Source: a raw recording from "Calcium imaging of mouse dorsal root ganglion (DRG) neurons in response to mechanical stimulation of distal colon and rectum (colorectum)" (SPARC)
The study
The authors record sensory neurons in T12 to S1 ganglia, kept ex vivo and still connected to the distal colon and rectum, while stimulating the gut mechanically (distension, mucosal shear) and then chemically, to learn which neurons respond and where they lie.

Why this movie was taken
It is one of many routine recordings, not chosen for what it shows, and may be uneventful. It films the L5 ganglion of a male mouse, 18.7 weeks, zymosan group (treatment not explained in the record). VGLUT2 sensory neurons express GCaMP6f, brighter when calcium rises; widefield. The stimulus, read from the file name, is fluid flow along the colorectal lining (mucosal shear; 20-30 ml/min in the record). Only a small share of a ganglion's neurons serve the colon. Top: fluorescence as deposited, reduced in size. Bottom: same field, aligned, each spot's rise over its baseline relative to its surroundings (black none, white 4%), lightly smoothed in space and time; it hides whole-field changes, and focus shifts, movement or debris can light it up. Rings or crescents there when tissue shifts are probably dust. 173 frames, one in 12 of 2075, so brief events can be missed. No time stamps; complete recordings of this series last about 30-35 s. Stimulus onset and scale are not recorded.

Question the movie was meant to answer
Do any neurons in this ganglion change their calcium signal during mucosal shear, and if so which, when and for how long?

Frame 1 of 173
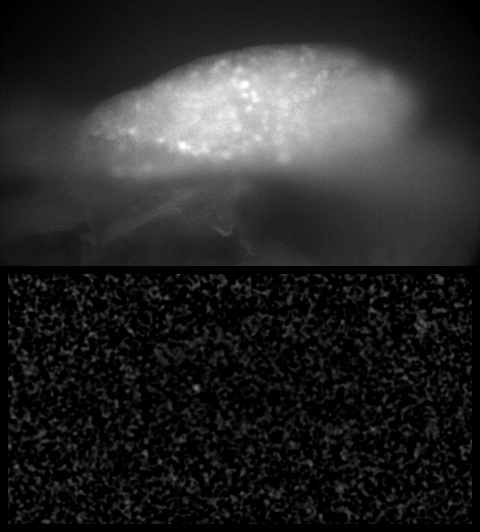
This L5 ganglion holds the cell bodies of sensory neurons whose axons run out to the hindlimb, skin, muscle and, for a small minority, the viscera. In other mouse work, colorectal afferents concentrate in the thoracolumbar and lumbosacral ganglia and are sparse at L5: in one imaging study with a similar preparation and the same kinds of stimuli, only 7 of 791 lumbosacral colorectal neurons lay there, all of them high-threshold stretch afferents (PMC6513768). Few or no shear responders would therefore be unsurprising. Flow along the colorectal lining should deform mucosal nerve endings and open mechanically gated channels. If spikes follow, they travel to the ganglion and invade the soma, where voltage-gated calcium channels open and GCaMP6f brightens. After a single spike it rises and recovers in a fraction of a second, fast enough to separate spikes at up to 4 Hz (PMC6513768); longer bursts should load more calcium and fade more slowly.

At the start, the ganglion is largely quiet. Many round somata already glow, packed most visibly along the near edge and centre, but this steady brightness reflects indicator level, resting calcium and focus more than firing; the blurred end probably curves out of focus, so activity there would be harder to detect. Against noise-level change elsewhere, one soma-sized spot inside the neuron-rich part of the ganglion sits slightly above its baseline. It may be a neuron with weak ongoing activity or calcium still decaying, but a single frame cannot separate that from noise or slight movement, nor tie it to shear.

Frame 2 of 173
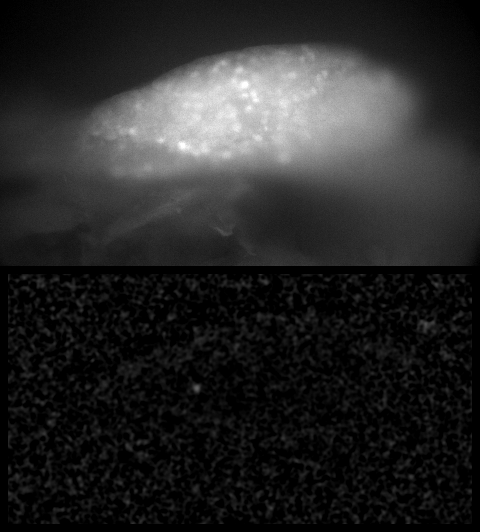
One neuron-sized spot in the crowded central part of the ganglion stays above its baseline, while the other VGLUT2 neurons show no distinct calcium rise. If the series' usual length applies, only about 0.2 s has passed. A soma that had fired shortly before would still hold raised calcium over so short a time, because pumps and buffers clear it slowly and GCaMP6f releases it with a lag. The spot keeps its place and compact shape as the surrounding flicker weakens, which makes the random noise considered earlier less likely. Temporal smoothing partly links the two frames, however, so this is not fully independent confirmation.

The cell is probably either spontaneously active or recovering from earlier firing; nothing yet links it to shear. A fainter, irregular patch persists at the margin of the blurred end, where slight tissue movement or a focus change is a likelier cause than a neuron's response.

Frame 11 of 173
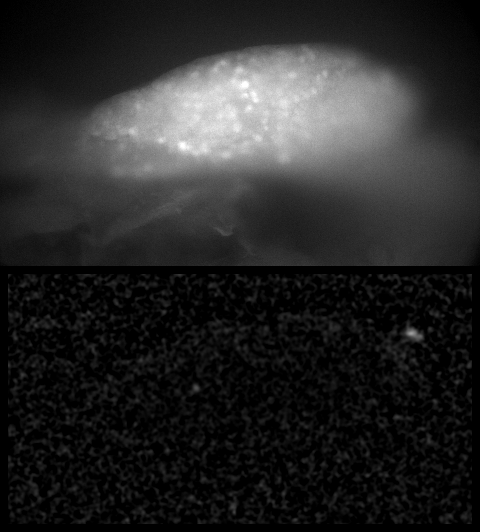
The same central neuron probably still holds slightly raised calcium, with no new neuronal response visible elsewhere. Its spot stays compact and in place and slips only from about 2% to 1.7% above its later level, over about 1.5-2 s if the usual recording length applies. After a single brief spike burst, pumps and buffers would normally have cleared much of the calcium by now. Low-rate ongoing firing or unusually slow clearance therefore fits better than recovery from one short event. A focus change is less likely, because the other focused somata keep their sharpness, but bleaching of this one cell's indicator could look the same. Without a fresh rise, nothing suggests that shear has recruited this cell.

The strongest new signal, at the margin of the blurred end, is probably not a neuron. It flickers, changes from patch to thin streak to irregular blob, and shifts position, whereas a soma should brighten in one fixed place. Drifting debris or movement of the ganglion's edge explains it better.

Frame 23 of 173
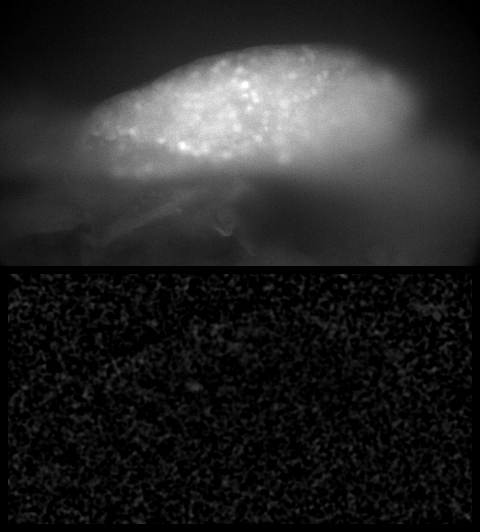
No VGLUT2 neuron shows a clear new calcium rise over roughly the next 2 s, so there is still no sign that shear has recruited cells in this ganglion. The somata that glowed from the start hold their brightness, as expected of resting indicator fluorescence.

The central neuron remains the only candidate for activity. Its signal continues to decline very slowly, to about 1.5% above its later level, with no fresh peak. Single frames make it look ragged, but averaged over about a second it keeps the same place and soma-sized outline, as calcium changing within one cell should. The slow fade still fits lingering calcium, thinning low-rate firing or selective bleaching of that cell better than tissue sliding or refocusing, which should also have altered neighbouring somata.

The marginal signal spreads, briefly looks ring-like and disappears, leaving only faint haze nearby. Its fade alone could resemble calcium clearance, but the changing shape better fits a particle or the ganglion's edge moving through focus, supporting the earlier non-neuronal reading.

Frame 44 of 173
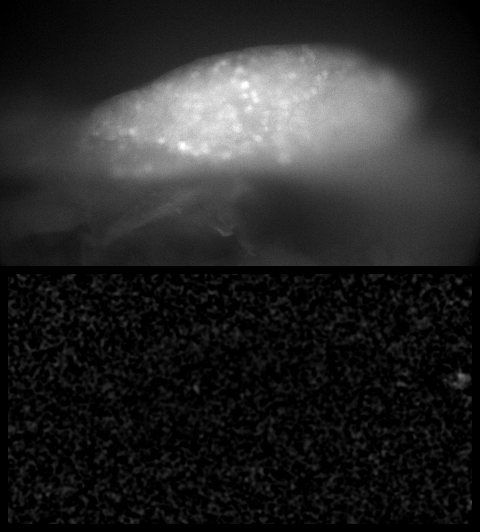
The ganglion stays nearly silent for about another 4 s, if the usual recording length applies. No VGLUT2 soma shows a strong calcium rise that lasts, so any shear-driven firing is absent, too weak or brief to register, or in cells out of focus. Because the stimulus onset is unknown, flow may also not have begun. One soma-sized spot near the ganglion's tapered end brightens by about 1% for roughly a second, around frames 28-31, then is gone. A few spikes in a neuron could do this, but it barely clears the noise and does not recur, so it cannot be called a response.

The central neuron keeps declining, from about 1.5% to 1.2% above its later level, still in place and soma-sized. It shows no rise beyond the noise, so new spike bursts are unlikely. A fade this long, about 8 s so far, is far slower than GCaMP6f's recovery from brief firing. It would need a slow calcium tail after strong earlier firing, or firing that gradually wanes; selective bleaching of this cell is a non-neural alternative.

The one strong new signal appears late, beyond the blurred end of the ganglion, where no somata are visible. It is irregular and has no matching cell body, so a particle drifting in the bath is likelier than a neuron.

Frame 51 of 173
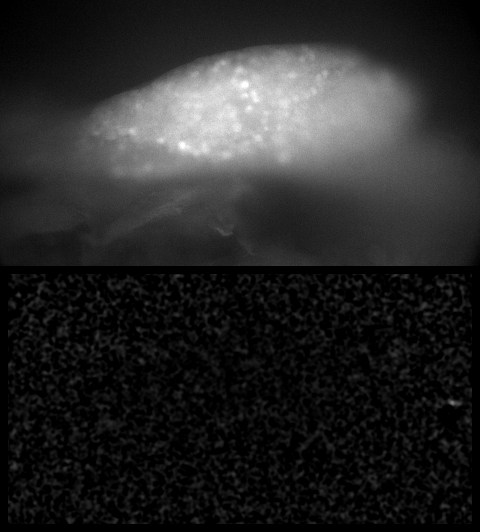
No VGLUT2 neuron in the ganglion shows a calcium rise over roughly the next 1.3 s, if the usual recording length applies. The bright somata hold their resting fluorescence. The central neuron is now hard to pick out in any single frame, but averaged over the interval it is still about 1% above its later level, half of where it started, and has no fresh peak. Its slow fade therefore continues, with no sign of renewed firing and still no shear response to time.

The signal beyond the blurred end persists but behaves even less like a neuron. It shifts gradually in one direction, changing from a patch to a bar, a ring-like form, paired crescents and then a thin streak, with a dark area beside it. Calcium entering a soma would brighten a fixed outline and then fade in place. A displaced edge paired with local darkening instead fits a particle or loose tissue moving through the light, supporting the earlier reading. Its motion probably reflects bath flow or slight tissue movement, and cannot be used to date the onset of colonic shear.

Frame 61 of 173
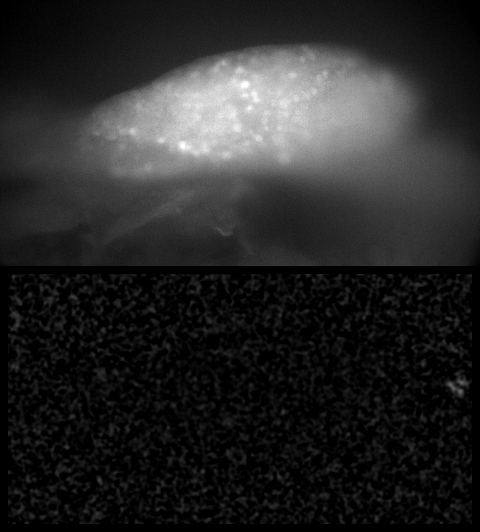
The ganglion's VGLUT2 neurons remain without a new response for roughly another 2 s if the usual recording length applies, about a third of the way through. No soma shows a fresh calcium rise that holds its place and outlasts the flicker. The central neuron's residue, under 1%, is lost in single frames but survives averaging and is still sinking. If flow has already begun, any colonic afferents here are silent, firing too sparsely to raise somatic calcium detectably, or out of focus. Sustained strong firing that began during the recording in a focused cell should have accumulated enough calcium to show.

The signal beyond the blurred end broadens and strengthens, then breaks into irregular fragments. Its earlier one-way drift gives way to small shifts about one place, so a particle carried steadily by bath flow is now less likely than one caught on tissue, or loose tissue, rocking through focus. The persistence alone could suggest prolonged calcium entry, but the changing outline and lack of a visible soma still argue against a neuron.

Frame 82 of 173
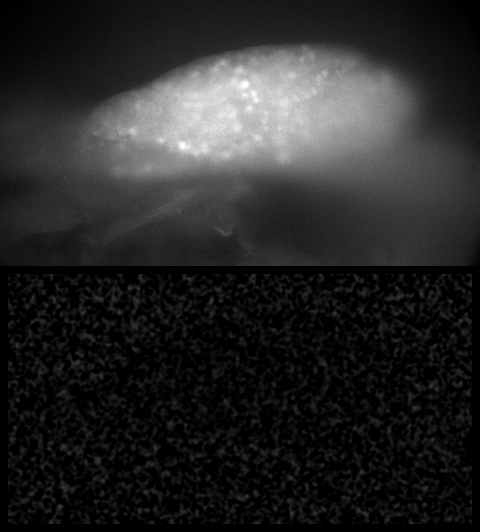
The L5 neurons remain quiet for about another 4 s if the usual recording length applies, taking the movie to nearly halfway. No VGLUT2 soma shows a new calcium rise that stays in place above the flicker, and the resting glow of the focused somata is essentially unchanged. The central candidate completes most of its fade, from about 0.8% to 0.4%, and becomes indistinguishable from noise near the end. Its one long, smooth decline, with no fresh peak, is not what a response to flow starting during the recording would look like. If shear is already under way, it has recruited no detectable focused neuron here. That would fit the sparse colonic innervation expected at this level, but a stimulus that has not yet begun would look the same.

The signal beyond the blurred end collapses early, leaves a small remnant at the extreme edge of the field, and is then gone. Calcium clearance would dim a soma in place, whereas this outward shift better fits a particle leaving the view. The previous note's preference for material caught on tissue therefore looks weaker: it was probably drifting after all, perhaps with a brief pause.

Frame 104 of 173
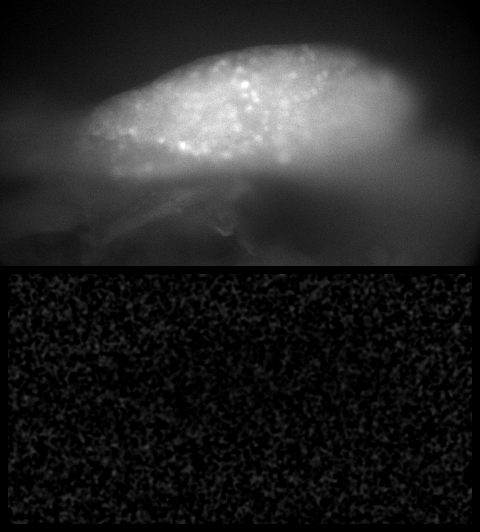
The L5 ganglion stays quiet for roughly another 4 s, if the usual recording length applies, which brings the movie to about 60%. No VGLUT2 soma shows a calcium rise: the signal is uniform flicker, no stronger over the neuron-rich region than outside the ganglion, and the focused somata keep the same resting glow. The central neuron has not brightened again, so steady ongoing firing there now looks unlikely, although occasional single spikes could still be missed.

The signal beyond the blurred end has not returned, as expected if a particle drifted out of view. The ganglion's edges also produce no paired bright and dark rims, so the tissue is holding still and movement is unlikely to be masking a sizeable response. The continued silence fits sparse colonic innervation at L5, but without a known onset it cannot separate neurons insensitive to shear from neurons not yet stimulated.

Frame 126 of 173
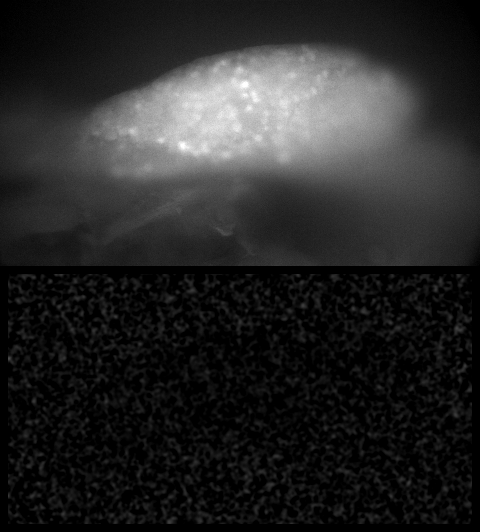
The L5 neurons stay quiet for about another 4 s if the usual recording length applies, nearly three-quarters of the way through. The focused VGLUT2 somata, including the central candidate, keep their resting glow with no calcium rise that outlasts the flicker. The flicker is weaker over the bright ganglion, so a rise of about 3% lasting a second in a focused soma should have stood out; a smaller one, or a single spike, might not. A very faint patch appears briefly just outside the ganglion's edge, but no soma lies there and it soon vanishes, so it is probably noise or passing material.

In other mouse work, zymosan given into the colon heightens pain responses to distension and reduces the share of mechanically silent colorectal afferents (PMC6288476). If this animal was treated that way, no such excitability shows in this ganglion. That says little about the colon's own afferents, however, because few or none may have their somata in view, and shear may still not have begun.

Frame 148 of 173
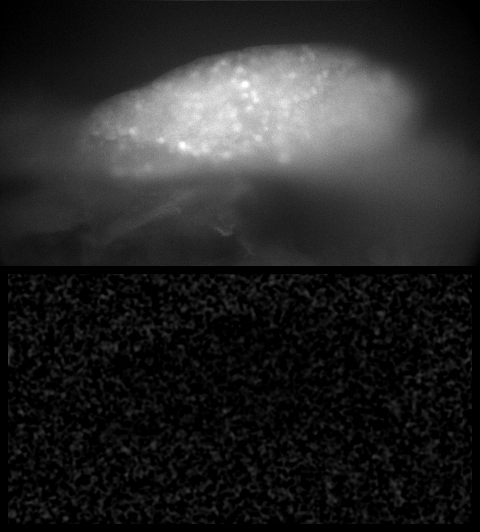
The L5 neurons remain quiet for about another 4 s if the usual recording length applies, with some 85% of the movie gone. No VGLUT2 soma, including the early central candidate, shows a calcium rise that keeps a cell-sized outline and outlasts the flicker, and the resting glow of the somata is essentially unchanged.

The only organised change is a very faint, broken line along the upper margin of the ganglion, which builds over roughly a second and then vanishes. A firing neuron would light up a compact soma, so a line following the tissue border is more likely a slight shift of the ganglion or its capsule. The earlier statement that the tissue is holding still therefore needs a small qualification, though a shift this weak should not hide a strong response. It could come from bath flow or gut movement passed along the nerve, but it is too faint to mark shear onset.

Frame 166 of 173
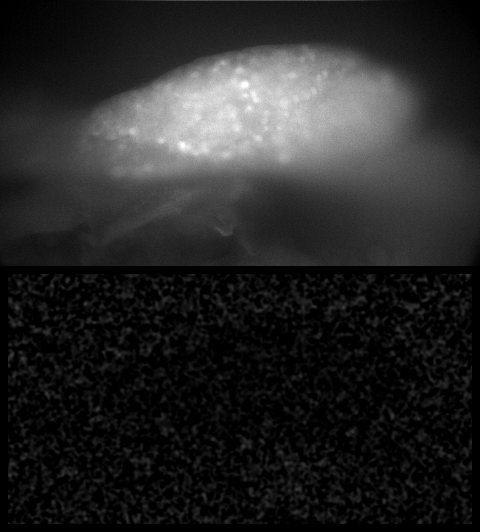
The L5 neurons stay silent for roughly another 3-3.5 s if the usual recording length applies, with about 96% of the movie gone. No VGLUT2 soma, including the early central candidate, shows a calcium rise that keeps a cell-sized outline and outlasts the flicker, and the focused somata hold their resting glow.

A trace barely above the noise reappears along the ganglion's upper margin early in the interval and is soon gone. Its return to the same border, without any soma lighting up, modestly supports the earlier idea of a slight tissue shift.

So far, no neuron here can be called a shear responder. The likeliest reason is that few or no colonic afferents have focused somata in view, though a late or absent stimulus would look the same. Single spikes could be missed, and a cell firing steadily throughout would be hidden in its own baseline.

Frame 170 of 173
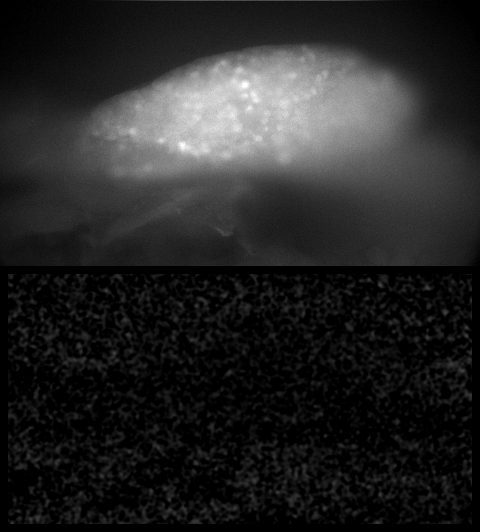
The L5 neurons stay silent for roughly another 0.7-0.8 s if the usual recording length applies, with only the last few frames left. No VGLUT2 soma, including the early central candidate, shows a compact calcium rise that persists. A neuron that had just fired a strong burst should still hold some calcium over so short an interval, so a sizeable late response in a focused cell is unlikely.

In the last of these frames the whole field suddenly dims, by about 4% on average, with the bath and surrounding tissue losing proportionally more than the ganglion. Calcium cannot fall everywhere at once, least of all outside the cells, so this is probably a change in illumination or something crossing the light path, not neurons switching off. The faint diffuse bands near both ends of the ganglion and below it appear with the dimming, where few or no somata are visible, and are most likely its uneven residue. None of this dates the onset of shear.

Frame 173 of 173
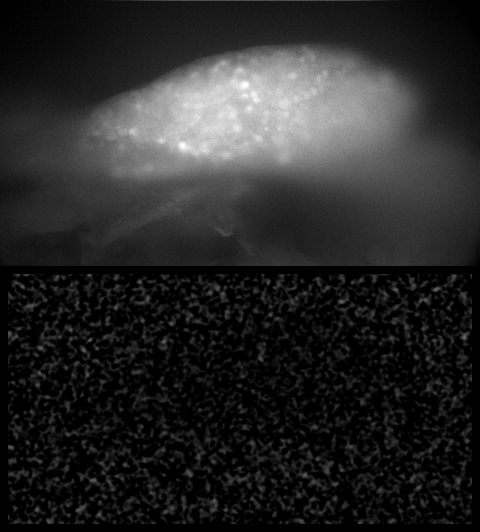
The L5 neurons end the recording as quiet as they have been for most of it. Over the last half second or so, if the usual recording length applies, no VGLUT2 soma, including the early central candidate, shows a compact calcium rise. The whole field, dimmed at the start of this interval, recovers to within about 1% of its earlier brightness, and the faint bands near the ganglion's ends and below it fade with that recovery without resolving into cells. Both therefore look like a lighting change, not afferents firing. The final flicker strengthens both inside and outside the ganglion, probably because temporal smoothing has fewer frames to average at the end, so it is not a late response.

The movie therefore identifies no shear responder and no response to time. Few or no colonic afferents among the focused somata remains the likeliest explanation: in a similar preparation the rare L5 colorectal neurons answered strong distension, not shear (PMC6513768). Shear-insensitive afferents, sparse spikes, out-of-focus cells or a stimulus outside this window cannot be excluded. One silent ganglion also cannot show whether zymosan changed colonic sensitivity.

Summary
L5 sensory neurons relay signals mainly from the hindlimb, with few axons expected from the colon. Shear should bend mucosal endings; if they spike, the spikes reach the soma, open calcium channels and brighten GCaMP6f. Times below assume the usual 30-35 s recording.

The ganglion stayed almost entirely quiet. One central, soma-sized spot began about 2% above its later level and faded slowly in place, halving by about frame 50 (about 9 s) and reaching the noise near frames 80-90 (about 16 s). It kept its size and showed no fresh rise, while other focused somata kept a steady glow and sharpness. Lingering calcium, waning firing or bleaching of that one cell could each explain it; refocusing is unlikely. A second spot near the tapered end rose about 1% for about a second (frames 28-31, about 5-6 s), barely above noise.

Changing, shifting signals at the blurred end's margin (up to about frame 23) and beyond it (from shortly before frame 44, about 8 s, until before frame 82, about 16 s) were probably particles or loose tissue. Faint traces along the upper border around frames 141 and 152 (about 26 and 29 s) suggest slight tissue movement. At frames 170-171 the whole field dimmed by about 4% and then mostly recovered, probably a lighting change.

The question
No neuron can be identified as changing its calcium because of mucosal shear, so there is no response onset or duration to report. The movie answers only partly. It argues against rises of about 3% or more lasting a second in focused somata, as frames 82, 104, 126, 148 and 173 illustrate. The central spot was already raised at the start and only declined, so it cannot be assigned to shear. The quiet is not a limit of the method: an L2 ganglion from another zymosan-group mouse, filmed during shear, shows several clearly active neurons.

The result fits earlier imaging in which only 7 of 791 lumbosacral colorectal neurons lay in L5, none a shear-sensitive type (PMC6513768). It does not show that this L5 lacks shear-sensitive neurons. Colonic afferents were not identified, stimulus onset is unknown, part of the ganglion is out of focus, and brief events, sparse spikes or steady firing could be missed.

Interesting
1. The central spot fades with a time constant of roughly 12 s, far slower than GCaMP6f recovers from brief firing. It could be a slow calcium tail after strong firing before the recording, or activity that wanes. That it is one cell's fluorescence is fairly likely; the cause is uncertain, because selective bleaching would look similar. All 2075 frames could reveal spike-like steps, and a second recording after a dark interval, with a calcium-insensitive co-label, would separate bleaching from calcium.

2. Neighbouring somata differ strongly in resting brightness and keep those differences throughout. They may differ in indicator level, depth or resting calcium. The pattern is clear, its cause is not. A calcium-insensitive co-label, optical sectioning, and calcium-free then ionomycin calibration would separate these.

3. The focused neurons show almost no detectable spontaneous activity, despite the zymosan group. Spontaneous firing is rare in healthy sensory neurons (PMC11017743), so uninjured neurons supplying other organs may simply be silent, though poor responsiveness is possible. Confidence is moderate that strong firing is rare here, low on why. Spinal nerve stimulation or high potassium would test viability, and colon retrograde tracing in zymosan and control mice would test sensitisation.

